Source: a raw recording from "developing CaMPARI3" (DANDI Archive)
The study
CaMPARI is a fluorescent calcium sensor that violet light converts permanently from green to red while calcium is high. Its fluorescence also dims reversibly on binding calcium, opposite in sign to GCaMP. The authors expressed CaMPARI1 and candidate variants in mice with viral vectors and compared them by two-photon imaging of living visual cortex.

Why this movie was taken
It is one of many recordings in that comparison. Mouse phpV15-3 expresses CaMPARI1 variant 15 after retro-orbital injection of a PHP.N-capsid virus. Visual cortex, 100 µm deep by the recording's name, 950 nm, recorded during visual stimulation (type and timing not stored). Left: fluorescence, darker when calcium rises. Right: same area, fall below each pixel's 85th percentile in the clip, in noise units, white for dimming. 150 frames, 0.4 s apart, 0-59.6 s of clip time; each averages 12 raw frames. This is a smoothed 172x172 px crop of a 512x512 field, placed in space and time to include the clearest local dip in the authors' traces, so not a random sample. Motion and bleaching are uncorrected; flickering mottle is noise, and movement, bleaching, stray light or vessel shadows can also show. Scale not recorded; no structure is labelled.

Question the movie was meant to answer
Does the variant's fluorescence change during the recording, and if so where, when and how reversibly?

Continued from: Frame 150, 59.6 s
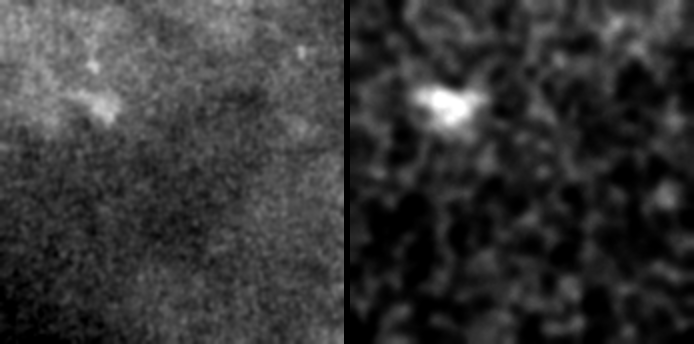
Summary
Variant 15 couples calmodulin to a circularly permuted EosFP. Calcium entering an active neuron should make the sensor bind its peptide and dim; pumps then clear calcium and brightness returns. One strongly fluorescent structure, probably a neuron or thick dendrite, behaves this way. At first it changes only with its surroundings. It dims on its own from about 13.4 s, is deepest near 15 s and has regained two thirds by 16.8 s. A weaker dip runs from 20.0 to 24.0 s, and a doubtful third, mixed with a field-wide slip, from 32.4 to 35.6 s. A strong fourth begins near 37.6 s, is deepest at 39.2 s, half recovered by 40.8 s and gone by 47.2 s. A weak fifth, from 56.0 s, partly eases by 58.0 s, then a surge deepens to the end. Beyond the shared slips, strong dips remove roughly a fifth of the body's fluorescence and weak ones less than a tenth. Body and side process usually dim together, suggesting one connected calcium compartment. The neuropil shows only field-wide slips, in which the structure loses its proportionate share.

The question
Partly answered. Fluorescence changes selectively in the bright structure's body and side process. The clearest evidence is 15.2 s, when it dims while the rest of the map is nearly black, and 38.0 to 39.6 s, when it falls much further than its surroundings. The first four dips reverse over about three to ten seconds, and brightness returns to its early level at 26 and 52 s, so lasting bleaching or photoconversion explains them poorly. This pace is near the half-time of about 2.4 s at which purified CaMPARI1 releases calcium (PMC6202339), so the sensor may prolong the signal. The fifth only partly reverses, and the surge at 58.8 to 59.6 s has no recorded recovery. Calcium is the best explanation but unproven, because motion is uncorrected. Stimulus timing, cell identity and general performance remain untested in this selected crop.

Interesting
1. The structure's dips differ in depth; the second starts before the first has fully cleared, and the fifth runs into the final surge. This could mean graded spiking, with calcium or bound sensor summing between bursts. Confidence is moderate for grading, low for summation. Simultaneous patch recording and imaging could relate spike number to dimming, beyond the clip's end.

2. Faint extensions join some dips: a streak along a diagonal neurite beyond the side process (15.2, 38.8 to 39.6 s) and a short arm opposite it (58.0 to 59.6 s). Connected neurites may share the calcium rise, but the diagonal neurite also faded near 28 s without a dip and stayed visible during the final surge, so focus may explain it. Confidence is low. Motion-corrected volumetric imaging with a static structural label could trace them.

3. The whole field dims repeatedly, near 6, 12 to 14, 20, 28, 32, 38, 44, 48, 53 and 59 s, without a steady rhythm, usually falling within about 1.5 s and often recovering over several. Bright and dim tissue lose in proportion, and thin processes fade with several slips, so depth movement or blood absorption is likely; in mouse visual cortex even calcium-insensitive GFP dims during drifting gratings (PMC12119086). A neural contribution is possible, because several of the structure's dips begin during slips, but confidence is low. A calcium-insensitive reference fluorophore, with pupil, running and breathing records, would separate these.

